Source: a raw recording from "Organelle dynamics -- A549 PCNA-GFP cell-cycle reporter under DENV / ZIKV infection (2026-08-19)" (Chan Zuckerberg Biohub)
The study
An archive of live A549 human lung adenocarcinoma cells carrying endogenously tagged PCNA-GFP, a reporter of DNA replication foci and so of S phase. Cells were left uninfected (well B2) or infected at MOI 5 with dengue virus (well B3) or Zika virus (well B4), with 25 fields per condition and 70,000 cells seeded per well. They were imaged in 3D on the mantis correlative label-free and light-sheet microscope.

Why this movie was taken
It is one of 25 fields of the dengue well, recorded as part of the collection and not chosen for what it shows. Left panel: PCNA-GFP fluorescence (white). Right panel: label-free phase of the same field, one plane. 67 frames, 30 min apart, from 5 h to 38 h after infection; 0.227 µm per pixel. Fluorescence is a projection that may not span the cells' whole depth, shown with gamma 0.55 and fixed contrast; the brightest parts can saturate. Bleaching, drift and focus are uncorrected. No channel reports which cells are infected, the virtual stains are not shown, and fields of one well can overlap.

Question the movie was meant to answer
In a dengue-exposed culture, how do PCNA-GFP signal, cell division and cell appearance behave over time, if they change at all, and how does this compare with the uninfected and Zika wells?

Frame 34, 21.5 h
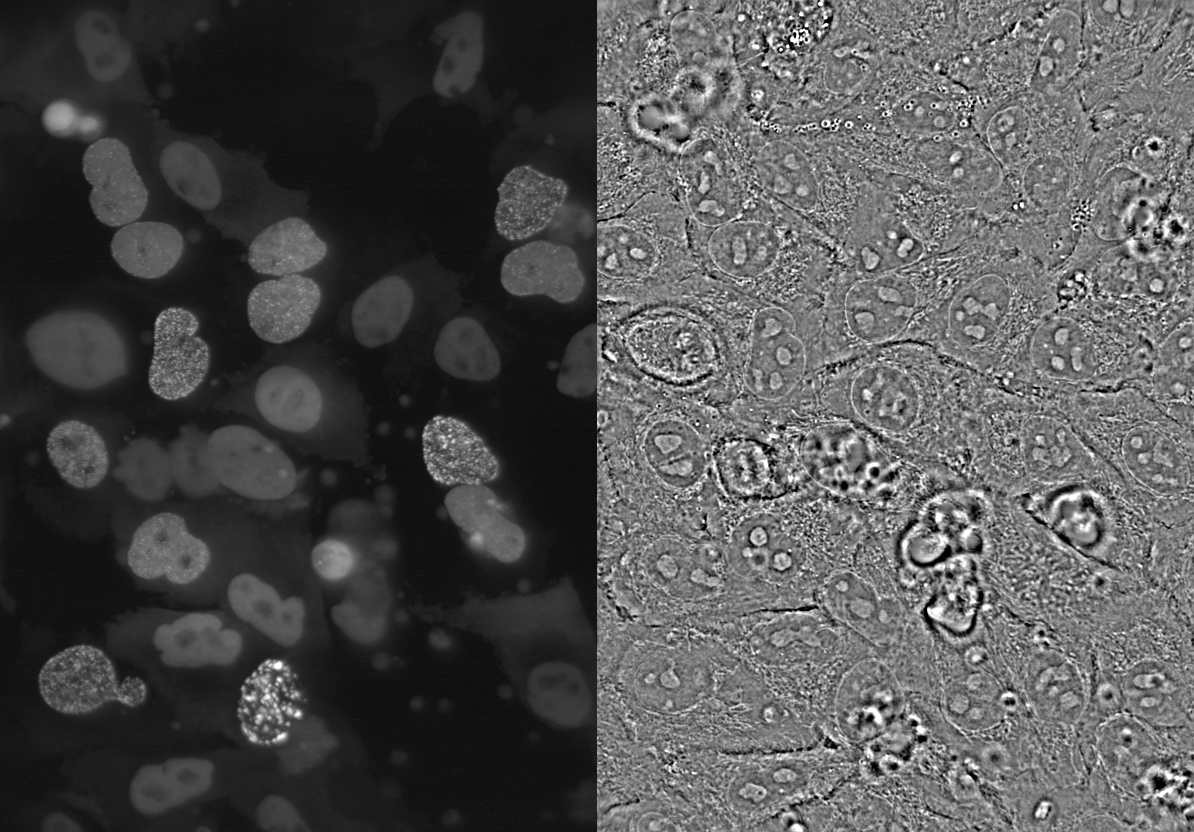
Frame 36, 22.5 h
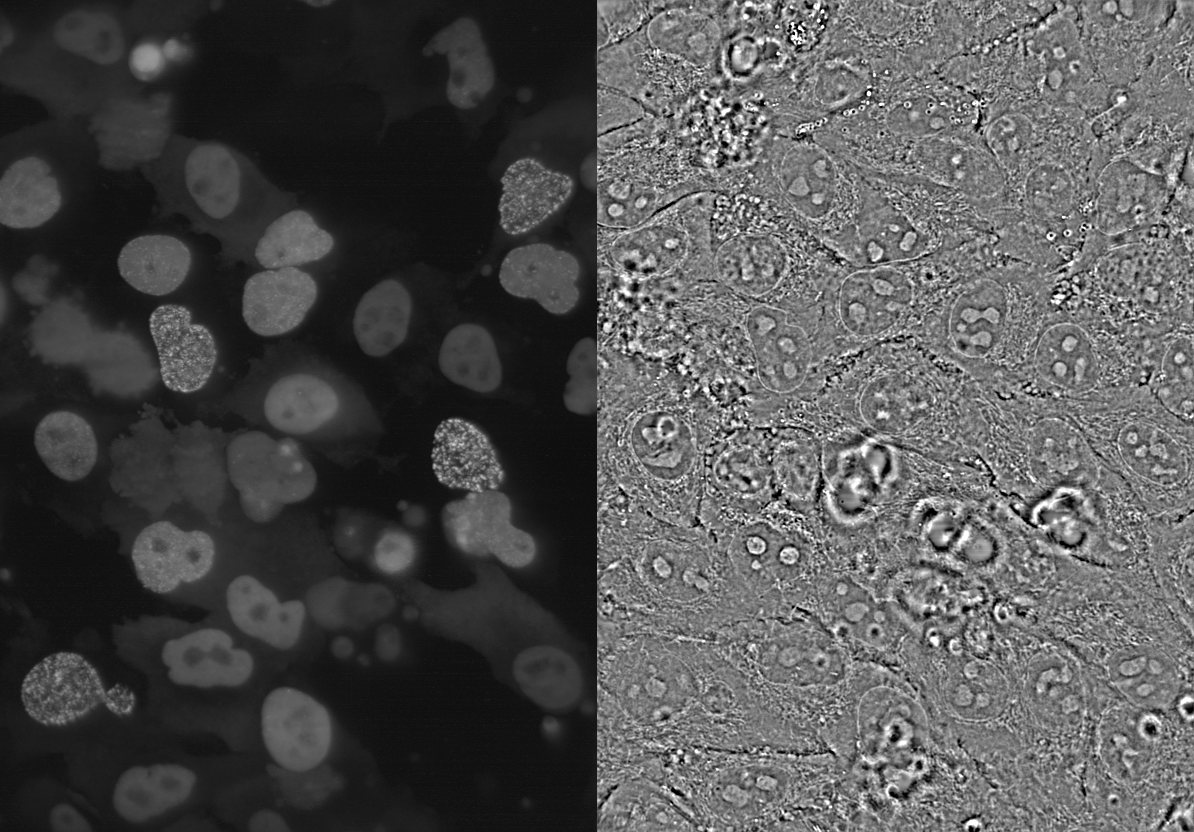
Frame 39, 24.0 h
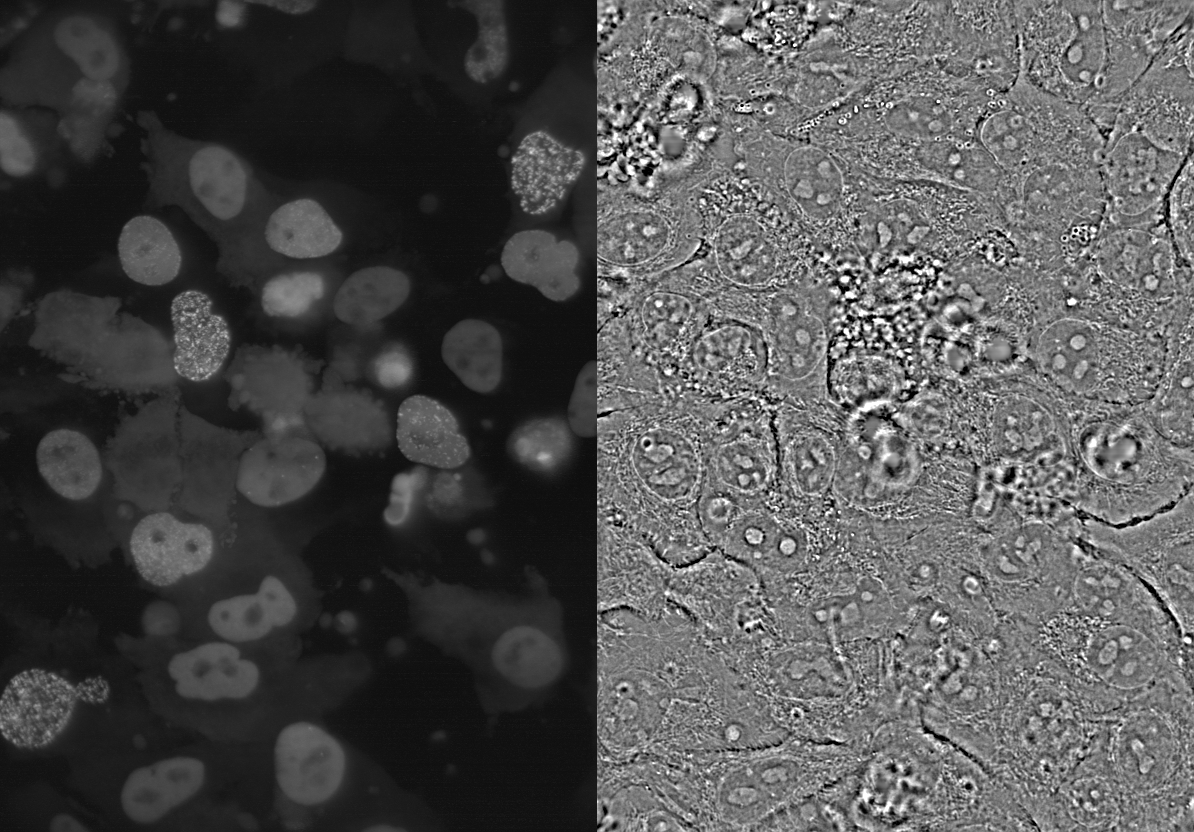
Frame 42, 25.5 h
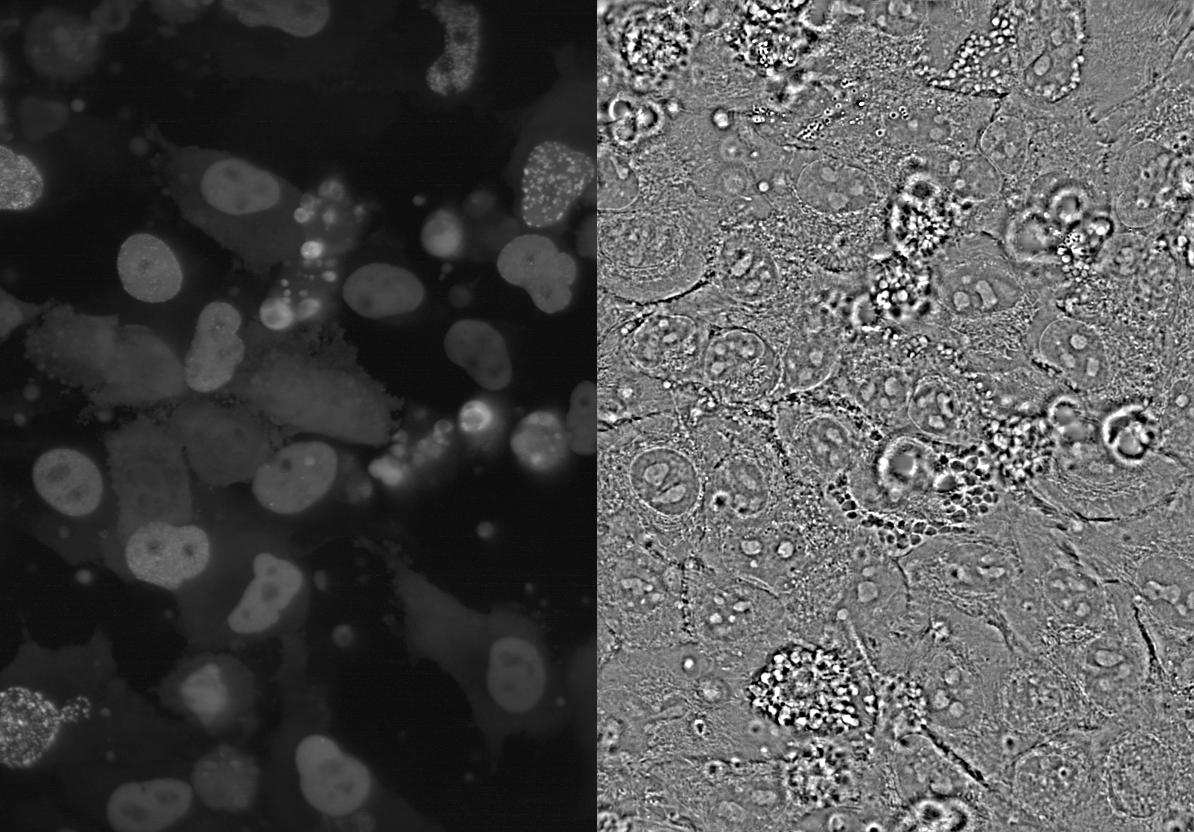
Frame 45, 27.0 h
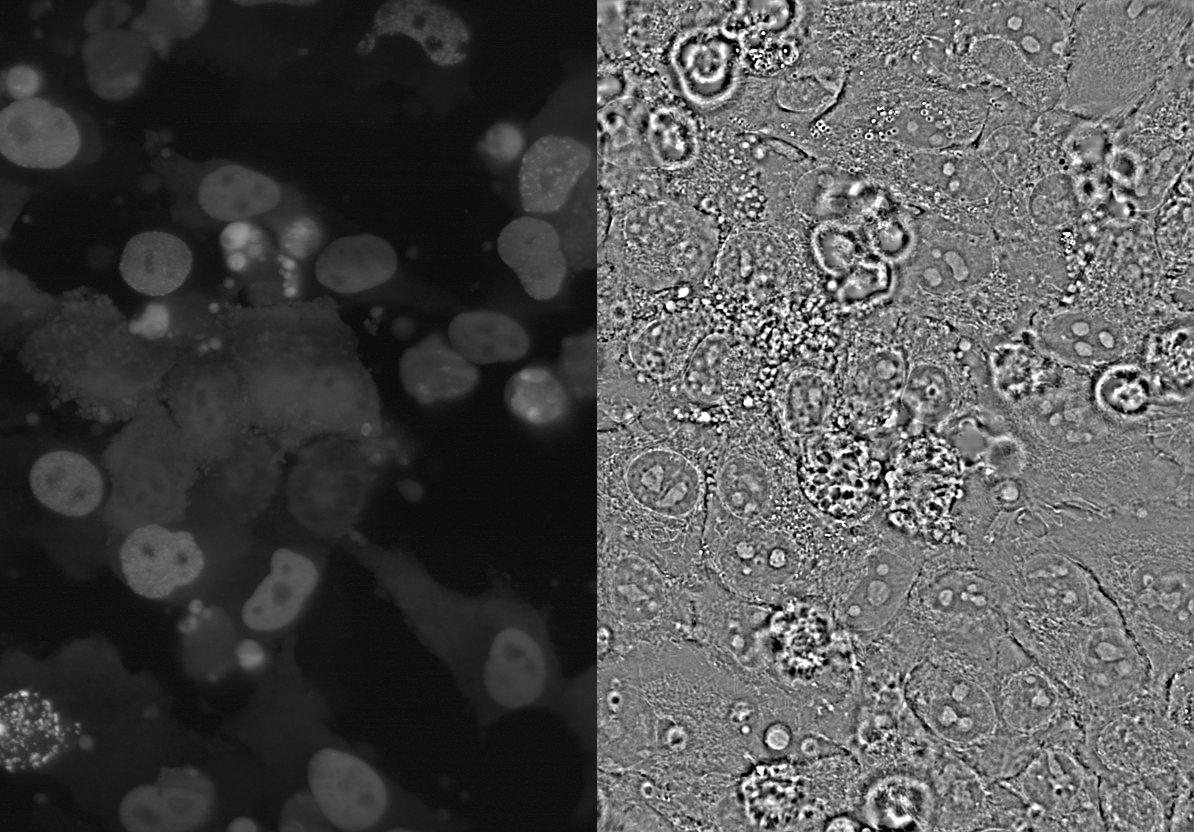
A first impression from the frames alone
Late-born daughters keep PCNA in the cytoplasm for hours, while undivided neighbours keep theirs in the nucleus. Phase shows nuclei in these daughters soon after division, yet PCNA fills the whole spread cell; faint nuclei appear after more than 5 h and cytoplasmic signal is still clear at 38 h. Over the same period, nearby cells that did not divide keep strong nuclear PCNA against dark cytoplasm. A plausible reading is that mitosis empties the nuclear pool and so exposes weak import or retention, which interphase nuclei conceal because they rarely have to refill. Nuclear pore damage by dengue protease is one candidate; a deep G1 or quiescent state, light stress and tag behaviour are others.

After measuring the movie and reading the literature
Slow nuclear PCNA refill also in uninfected cells
In this dengue movie the 3 late-born cell families measured were slow to return the replication protein PCNA to their nuclei, but so were 5 of 7 late-born families in uninfected wells, so the delay cannot be credited to the virus on this evidence.

What could not be tested comes first: infection is unmarked, no import reporter or photobleaching exists, and only three late dengue divisions, all in one field, could be scored. Mechanism is therefore open.

When a cell divides, its nuclear envelope opens and PCNA spreads through the cell; it must then return to the new nuclei. The first reader saw this return stall in late daughters of a dengue field and suggested that division exposes weak import.

The observation holds. Daughters born at 21.5 h spread with PCNA filling the cell, while phase showed nuclei within 1-2 h. Their nucleus-to-cytoplasm ratio was 0.8-1.2 at 2-5 h, and one stayed at 1.1-1.2 to 10 h. The 23.5 h pair lagged by hand-placed spots, then recovered. The lower-left pair is weaker: a faint nucleus shows within an hour. Two undivided neighbours had ratios of 2.5-12. Two further late pairs never refilled but looked granular or vacuolated, probably dying.

The interpretation is not supported by the controls. Scoring a ratio below 2 at 1.5-4 h as slow, 3 of 3 late dengue divisions and 5 of 7 late uninfected ones were slow, against 1 of 5 and 0 of 5 early ones. One uninfected daughter born at 33 h still had a nucleus darker than its cytoplasm when the movie ended, while its sister recovered after about 4 h. The ratio fell with birth time in both wells (rho -0.69, n=12 uninfected; -0.76, n=8 dengue). One Zika pair looked almost uniform for about 7 h and then gained replication foci.

Some measurements go the other way. Two of 7 late uninfected divisions were fast (3.17, 6.24), and both divisions in the sparse uninfected field were fast. The uninfected early-late difference is p=0.073 with one estimate and 0.048 with the other. Dengue late values are lower, not significantly, with the second estimate (p=0.27). No uninfected daughter with a ratio near 1 could be followed beyond 5 h, so the 10 h case has no matched control, and a modest or longer dengue delay remains possible.

Projection could contribute: flat cells push the ratio towards 1, and the ring inflates it in small cells. This may exaggerate the birth-time trend, but hardly explains sisters that differ in one frame.

The nearest opened paper already reports low nuclear tagged PCNA for 8-10 h after division; what remains is the lasting cytoplasmic pool and the trend. Nucleoporin loss in dengue-infected Huh7 cells makes a viral part plausible but is not needed. Deciding tests: automated scoring of all 75 fields with the archive's tracks, an import reporter, and a light-dose control.

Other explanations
1. Dengue protease damages pores and slows import. For: nucleoporins fall in DENV-infected Huh7 cells by 24-48 h; daughter A1 stays at 1.1-1.2 to 10 h, the longest near-uniform case measured. Against: 5 of 7 late uninfected divisions are also slow. Untested directly. As main cause, about 0.07.
2. Infection adds a modest or longer-lasting delay to the general one. Compatible with the lower upper-quartile values and with A1; untestable with 3 divisions from one field. About 0.15.
3. Dying or stressed daughters. For: 2 of 5 late dengue divisions are granular or vacuolated and never refill. Against as a full account: B and A2 partly recover. Explains part of the cluster.
4. Light stress, crowding, medium ageing or deeper G1. For: N/C falls with birth time in both wells. Against: 2 of 7 late uninfected divisions are fast, the trend pools fields of different density, and no light-dose control exists. Untested.
5. Optical or processing artefact. The projection may miss part of the depth, so flat daughters, whose nuclear column includes cytoplasm, give N/C nearer 1 than round or compact cells; the ring leaves small cells and inflates their N/C. These can exaggerate the fast-slow gap and possibly the birth-time trend. They do not easily explain two uninfected sisters in one frame at 0.91 and 1.98 (4.5 h). Gamma was undone and saturation was negligible.
6. Neighbour contrast reflects cell-cycle stage, not concealed weak import. Likely, untested.

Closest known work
Nearest opened: PMC5464964 (passages read). Endogenous mRuby-PCNA spreads to the cytoplasm at nuclear envelope breakdown, nuclear level stays low for the first 8-10 h after mitosis and then rises, and PCNA loss marks quiescence in several cell types. Same: low nuclear PCNA in G1. Left over here: a cytoplasmic pool lasting hours and a dependence on birth time, neither found in the passages read (the whole paper was not read).

PMC7354628 (passages read): DENV and ZIKV protease lowers nucleoporins in Huh7 cells at 24-48 h. Same viruses and time window; fixed cells, no PCNA refill in the passages read.

PMC5069676 (abstract only): active export of PCNA to the cytosol in leukaemia cells; other cell type, not tied to mitosis.

PMC10620154 (abstract only): imaging light prolongs mitosis; different readout.

PMC10359942 (abstract only): mothers facing glucose loss set daughter quiescence; no PCNA localisation in the abstract.

PMC3966871 and PMC8290049 (opened, searched for PCNA, no match) do not bear on this.

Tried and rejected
- Dengue-specific delay as the main account: not supported, 5 of 7 late uninfected divisions are also slow.
- Saturation or gamma as the cause: rejected.
- 'Nuclei absent for more than 5 h' as a rule: rejected for pair E.
- Permanent import failure: not supported; B2, the uninfected 33 h right daughter and, by eye, one Zika pair recover. A1 did not clearly recover before it was lost.
- Discarded or weak values: B1 at frame 63 was mis-centred (N/C 0.11) and dropped. For the Zika pair at frames 28-34 one spot fell outside the cell (C about 2), so those N/C values (1.62, 3.21) are not used. B2 and E's sister are outside the 1.5-4 h score. Pairs at frames 35 and 44 were not measured.
- Not done: automated scoring, blind centring, a density-matched comparison, late divisions in other dengue fields.

